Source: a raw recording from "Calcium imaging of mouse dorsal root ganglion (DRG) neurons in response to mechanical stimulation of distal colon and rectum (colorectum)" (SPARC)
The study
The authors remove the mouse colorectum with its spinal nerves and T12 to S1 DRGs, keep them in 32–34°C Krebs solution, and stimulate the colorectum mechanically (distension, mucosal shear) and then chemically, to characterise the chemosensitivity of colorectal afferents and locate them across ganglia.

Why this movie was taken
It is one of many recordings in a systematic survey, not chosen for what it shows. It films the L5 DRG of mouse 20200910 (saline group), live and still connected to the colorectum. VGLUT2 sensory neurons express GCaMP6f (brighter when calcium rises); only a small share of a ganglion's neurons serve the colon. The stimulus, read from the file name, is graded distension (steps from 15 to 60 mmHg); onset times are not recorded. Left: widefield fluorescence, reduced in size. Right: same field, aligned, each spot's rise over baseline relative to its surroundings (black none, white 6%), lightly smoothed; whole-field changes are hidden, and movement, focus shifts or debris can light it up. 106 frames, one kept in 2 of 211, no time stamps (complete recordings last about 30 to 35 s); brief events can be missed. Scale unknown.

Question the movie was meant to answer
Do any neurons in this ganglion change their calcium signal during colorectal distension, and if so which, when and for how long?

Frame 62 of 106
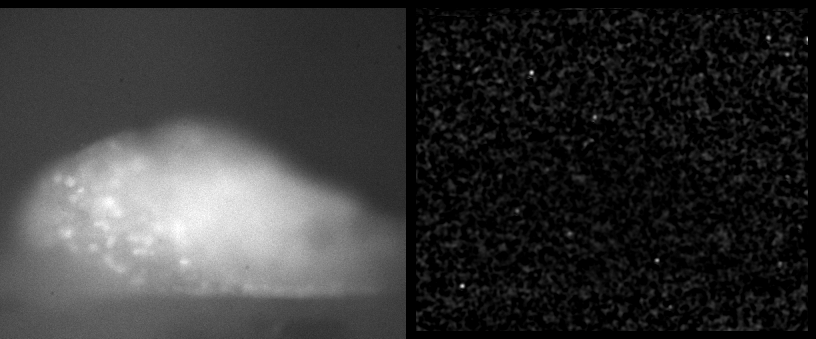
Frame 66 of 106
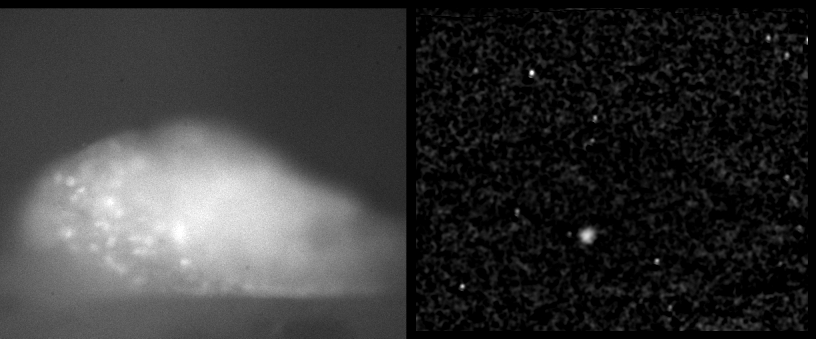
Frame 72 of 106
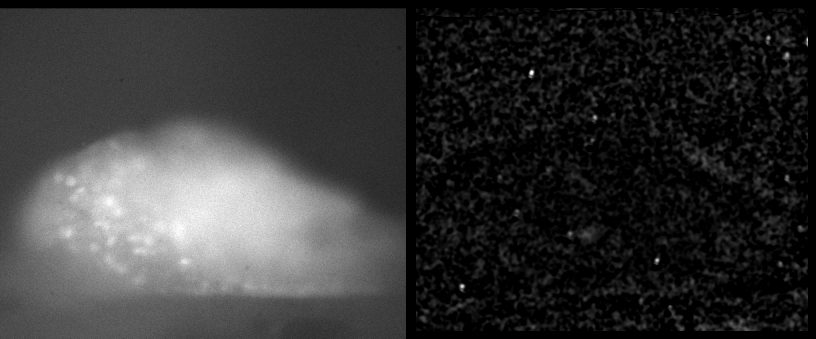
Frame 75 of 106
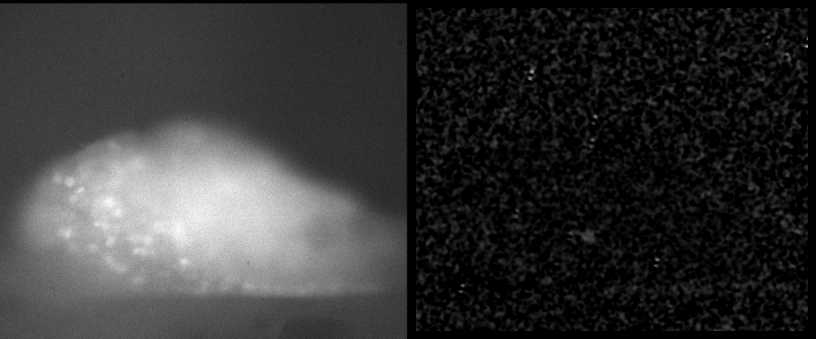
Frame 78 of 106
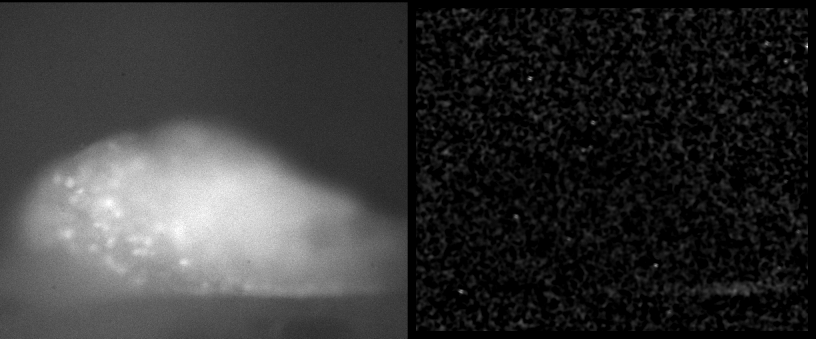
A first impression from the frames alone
A single L5 neuron is recruited only at the fourth and largest probable distension step. Seen: a compact, cell-sized rise coincides with a soma already visible in the raw image. It starts one or two images after the fourth displacement, peaks in frames 66-67 and is absent at the three smaller displacements. The ganglion holds still during the rise, so movement explains it poorly. Established: L5 is mainly somatic, and the few colorectal afferents reported there were high-threshold muscular units (PMC6513768). Inference: if the displacements mark 15, 30, 45 and 60 mmHg, this is a rare L5 colonic afferent with a threshold between the last two steps. A single trial cannot exclude chance firing or direct excitation by the tug.

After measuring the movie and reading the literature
One L5 neuron lights up at strongest stretch
In a mouse sensory ganglion that rarely serves the bowel, one cell gave one brief calcium signal just after the largest of four probable bowel-stretch steps and none at the other three; this fits a known kind of high-threshold bowel neuron, but a single trial cannot rule out chance or a tug on the nerve.

What is missing comes first: the tests that would prove the cause (repeated 60 mmHg steps, a pressure log, colon tracer) cannot be run here, and the only other recording of this ganglion shows no response at the site.

The colon sends few fibres to L5, where most neurons serve skin and muscle. In this movie one cell gives one calcium transient, at one of four displacement steps. It is soma-sized, rises over frames 63-65, peaks at about 5% above its surroundings, and has lost about three quarters of that by frame 71, with a weak tail to about frame 80. It is the strongest event in the cell-bearing tissue.

The stimulus can be read from the movie. The deposited stack was already stabilised, so its black border and a dust speck record how far the ganglion was pulled: four square displacements of about 4, 6, 7 and 8-9 pixels, starting at frames 5, 24, 43 and 61. This matches the published four pressure steps, but the match is inferred. The cell starts 2-3 frames after the fourth begins. The four responses were 0.43, 0.33, -0.03 and 4.25%, each ± 0.24.

Processing did not make it. It is present in unsmoothed counts of the left panel. Shifting the resting image by one pixel, about the residual motion, changes the site by 0.5% at most, and blurring by 0.15%. Frame thinning and size reduction can hide events but would not invent a soma-sized one lasting six frames (inference). Some evidence cuts the other way: weak changes with a similar time course occur at 27 other places, at 0.14-0.38 of the size, so the tail may be partly movement. I therefore drop my earlier idea that the cell falls silent during the step. The active spot also lies 5-6 pixels from the resting bright blob, so it may be a neighbour, and clipping makes the amplitude a minimum.

The best reading is a high-threshold colorectal afferent. The nearest paper, from the same group and preparation, found seven L5 colorectal neurons among 791, all high-threshold (PMC6513768); tracing labels a few scattered L5 cells, and units starting near or above 40 mmHg are known. What is left as new is one possible further example, perhaps with a threshold between 45 and 60 mmHg. The source paper pools such cells and does not describe this one in the text read.

Two rivals remain open. A random event would fall just after one of the four step starts about 11% of the time. A tug on the nerve could excite a neuron without any gut ending, although the nearly equal third displacement had no effect. Lyr2 differs in focus and may not be an independent trial, so its silence weakens the claim without refuting it.

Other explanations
1. Chance firing of a somatic or other neuron: about 0.15. For: one event, one trial, L5 mostly somatic, no repeat. Against: no comparable event elsewhere in the 106 frames. One random onset would fall within 3 frames of one of the four step starts about 12/106 = 11% of the time, 3% for the fourth alone (own calculation, after seeing the data). Not excluded.
2. Distension-evoked but not through an ending in the gut wall (tug on nerve, root or ganglion): about 0.17. For: displacement is largest at step 4. Against: one cell responds, and the third displacement is nearly as large (7 vs 8-9 px) with no response. Not excluded.
3. Movement, focus, alignment or processing artefact: about 0.02. For: weak step-linked changes are widespread (27 maxima, gains 0.14-0.38). Against: shifting the resting image by 1 px changes the site by at most 0.5%, by 2 px in y at most 1.0%, and a 1-px blur by -0.15%, while residual motion is at most about 0.9 px; the transient fades while displacement holds. Artefacts in the L2 movie 20200825 are plateau-shaped, at many sites and several steps.
4. Dust: about 0.01. Specks are smaller and light up at every displacement.

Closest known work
NEAREST: PMC6513768 (opened). Same group, ex vivo preparation, indicator and stimulus. Same: L5 colorectal neurons responding only to noxious distension (7 of 791, all high-threshold muscular). Differs: pooled; no per-cell threshold above 45 mmHg or time course in the text read. Left as new: only one possible further example, with a possible 45-60 mmHg threshold.
PMC7991386 (opened): source paper; same protocol and classes, pooled. Single-spike transients last 1.31 ± 0.19 s.
PMC4983623 (opened): 2 of 8 high-threshold colonic units began near 40 mmHg. Differs: splanchnic nerve recording, ramp distension.
PMC6288476 (review, opened): serosal/vascular afferents respond above 40 mmHg, about 45 in tube preparations, and occur in the pelvic pathway. Differs: no L5 imaging.
PMC11263295 (opened): distal colon tracing labels a few scattered L5 neurons. Differs: anatomy only.

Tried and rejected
Tracking the left panel found little motion because the deposited stack is already stabilised; replaced by border and dust tracking. One script failed on an unsupported argument. 
Lyr2 as repeat: site change 0.24% (nearby maximum 0.94%, field SD 0.41); broad-scale 0.25% against 2.46% in the main movie. Injected copies at full, half and quarter size with increasing blur gave 4.58, 2.47 and 1.26%, so a moderately blurred repeat would be seen but strong defocus could hide it. Whether Lyr2 is a separate trial was not settled by brightness fluctuations (peak r 0.59 background, 0.36 tissue). 
'Falls silent within the step': rejected. A single exponential from frames 67-71 predicts 1.1 falling to 0.3% at 72-76; observed 1.2-1.8%, then less after release. This could be weak continued firing or the shared step-linked component. 
Blob test: of 49 resting blobs, the overlapping one (230,178) follows the cell (r 0.87, gain 0.42); the next are the edge (243,385), r 0.58, gain 0.50, which shifts at every step, and (184,182), r 0.50, gain 0.15; median r -0.04. 
Detector positive controls: L1 (118,291), L5 shear (142,155) and (104,202), though movement contaminates the shear movie. No usable responder in the zymosan L2 movies 20200608 and 20200825.

